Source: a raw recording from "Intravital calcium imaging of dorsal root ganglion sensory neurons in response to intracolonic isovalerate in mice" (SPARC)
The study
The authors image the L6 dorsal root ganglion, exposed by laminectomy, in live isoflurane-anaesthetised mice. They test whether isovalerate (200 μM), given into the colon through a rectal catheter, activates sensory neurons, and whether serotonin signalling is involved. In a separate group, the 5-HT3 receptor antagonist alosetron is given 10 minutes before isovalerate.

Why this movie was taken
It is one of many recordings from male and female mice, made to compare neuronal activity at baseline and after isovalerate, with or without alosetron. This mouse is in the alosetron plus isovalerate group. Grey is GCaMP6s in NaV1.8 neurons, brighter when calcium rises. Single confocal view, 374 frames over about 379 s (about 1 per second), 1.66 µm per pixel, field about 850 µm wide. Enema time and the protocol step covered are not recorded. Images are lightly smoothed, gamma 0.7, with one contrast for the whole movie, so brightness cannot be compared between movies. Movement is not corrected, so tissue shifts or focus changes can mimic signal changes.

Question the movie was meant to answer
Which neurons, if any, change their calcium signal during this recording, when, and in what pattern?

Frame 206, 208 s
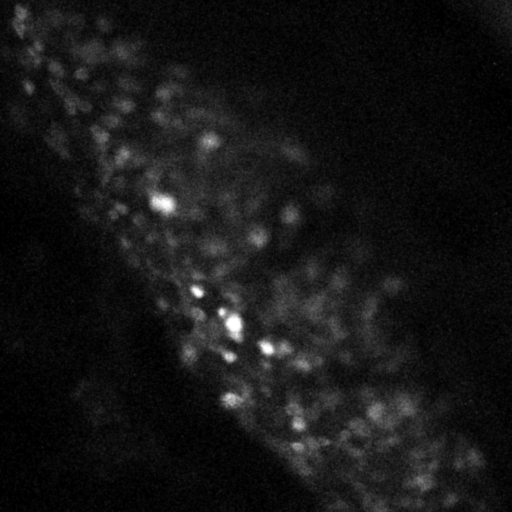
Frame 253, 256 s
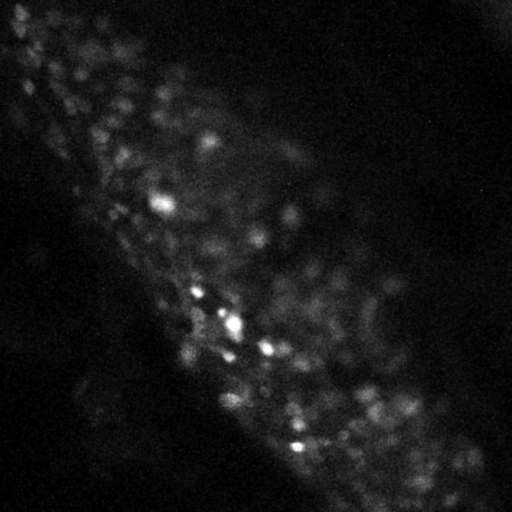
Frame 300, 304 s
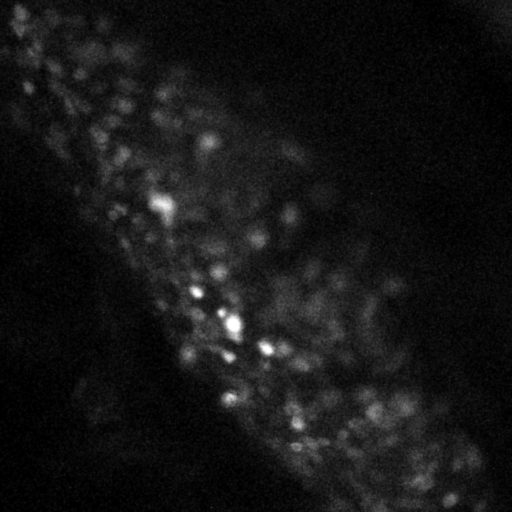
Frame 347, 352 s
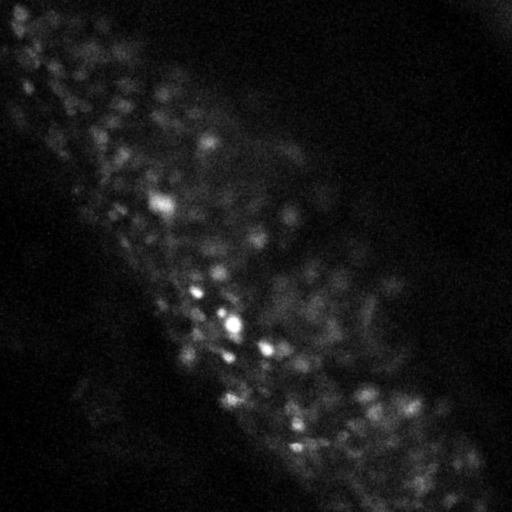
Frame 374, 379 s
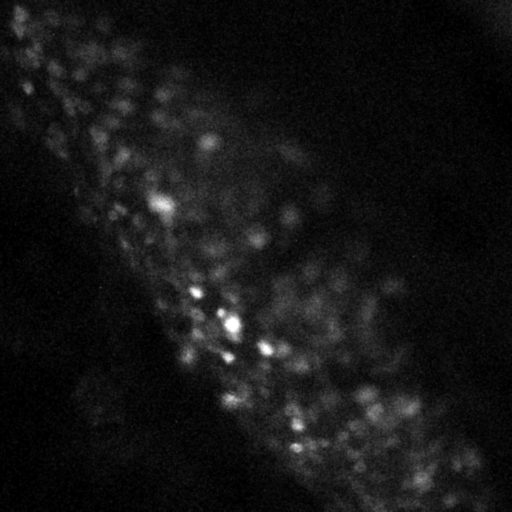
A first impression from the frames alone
Two silent neurons switch on together and pulse in step about every 6 to 7 s. Seen: both are quiet until about 206 s, then rise together and pulse largely in step to the end, with a shared low point near 363 s, while a soma lying between them does not follow. Known: sensory neurons in a ganglion have no conventional synapses on each other, so matched pulses need a shared peripheral stimulus or non-synaptic coupling through gap junctions or satellite glia. Inference: a rhythmic target such as colon or sphincter muscle could drive both, or the two could be coupled across an intervening non-member. A specific pair with its own rhythm is not explained by the background.

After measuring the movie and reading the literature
Two nearly quiet sensory neurons start firing together
In one anaesthetised mouse, two sensory nerve cells about 84 µm apart, almost silent for 200 seconds, switched on in the same second and then flashed together about five times in six, irregularly rather than to a fixed beat; why is untested, but other cells joined some flashes, so a shared signal from the body is most likely.

First, what failed or could not be tested. The "6 to 7 s" rhythm is not there: intervals run from 2 to 11 frames and spectral peaks are no larger than after shuffling them. The cause cannot be tested, because no organ pressure, enema time or nerve block was recorded. No other movie shows the same switch (0 of 5).

What is seen is one pair in one mouse. Cells A and B lie about 84 µm apart in the L6 ganglion. A is silent for 200 s; B gives two small solitary bumps that A does not share. At frame 204, about 206 s, both rise in the same frame, by 19 and 11 resting standard deviations. From then on 25 of 31 rises in A have a rise in B within one frame, and 25 of 30 the reverse, more than any circular shift gives. Eleven rises are unshared, so these are two cells and the lock is incomplete. The change correlation is 0.67, and it drops to 0.48 at the end.

The processing did not create this. The movie is a single confocal view rather than a projection, with light smoothing and a gamma. Unregistered data without background subtraction give the same 0.67, neither cell saturates, the signal vanishes between them, and pulses do not follow movement. One-second frames and slow GCaMP6s do blur bursts and limit any statement about order.

The two are not alone. Cell F shares 9 of its 11 rises with A and 10 with B, E shares 5 and 4 of 5, and D shares 11 and 9 of 12. Cells C and I do not share significantly. At frames 268-269 all 7 measured cells, chosen because they were active, rise together (p=0.002). Another three cells, 92-214 µm apart, are synchronous from the start. Yet removing five cells' signals leaves the pair at 0.66. One female mouse has two steadily synchronous pairs of 772; three of the four movies without any have too few active cells to count.

My inference is a shared peripheral event recruiting neighbouring receptive fields in a pelvic organ or other L6 territory. L6 held most colorectal afferents in an ex vivo study (PMC6513768). Spinal backfiring, surgical irritation and coupling within the ganglion remain open.

The nearest paper I opened describes clustered firing in nerve-injured ganglia and none in uninjured ones (PMC12140901). What is left is a sustained joint switch-on of two non-adjacent cells without deliberate nerve injury, counted once. The record is silent on it, and the probable parent paper and key coupling papers could not be opened. Lidocaine on the nerve with rectal and bladder pressure would decide.

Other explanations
1) Coupling inside the ganglion (gap junctions, satellite glia, cross-excitation), 0.12. For: specific pair; A leads B by about 0.15 s, below frame time. Against: no correlation before onset, B's bumps at 172 and 189 not passed to A, 11 unshared rises, soma between unaffected. Glia are unlabelled, so untested.
2) Spinal backfiring (dorsal root reflex), 0.10. For: could reach scattered cells at once, as at 267-268; related slice result in an abstract only (PMC9539274). Against: isoflurane should reduce it (established knowledge). Untested.
3) Surgical injury discharge or local vascular/mechanical drive, 0.10. For: blood vessel movement triggers clustered firing after nerve injury (PMC12140901). Against: not seen there in uninjured ganglia; pulses here do not track tissue motion. Vessels not imaged.
4) Artefact, about 0.03. Tested and not supported; a gradual drift of about 2 px exists.

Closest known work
Nearest opened: PMC12140901, clustered firing of adjacent DRG neurons in vivo. Same: neurons fire together without an applied stimulus. Differs: nerve-injured ganglia, adjacent cells, sporadic events, none seen in uninjured ganglia. Left as new: one pair of non-adjacent cells, without deliberate nerve injury, going from near-silence to about 170 s of joint pulsing.
PMC11017743 (opened): spontaneous GCaMP6s activity in L4 DRG, stopped by lidocaine on the nerve. Same: ongoing in vivo transients of peripheral origin. Differs: inflamed paw; no pair synchrony in the passages read.
PMC6513768 (opened): colorectal afferents in L6 ex vivo responding to distension or flow. Same ganglion; imposed stimuli, no spontaneous pair in the passages read.
PMC6288476 (opened): review; passages read do not describe this.
PMC10105732 (opened): Piezo2 in colonic sensation; passages read do not describe synchrony.
Not opened: Zheng et al. 2022 (PMC8776619, unavailable); Kim et al. on gap-junction coupling (from memory, PMC5017920 unavailable), a lead that could make this less new. Abstracts only: PMC11024818, PMC9539274.

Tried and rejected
Fixed rhythm. Bleed-through, neuropil, motion, registration and saturation as causes. Both cells fully silent before onset: true for A, not for B. Isolated pair: rejected. Pair fully explained by the other active cells: rejected, partial r 0.66. H's negative correlation with A (-0.52) is a ring-subtraction artefact; raw 0.01. Not testable: enema link, drug effect, organ, coupling.

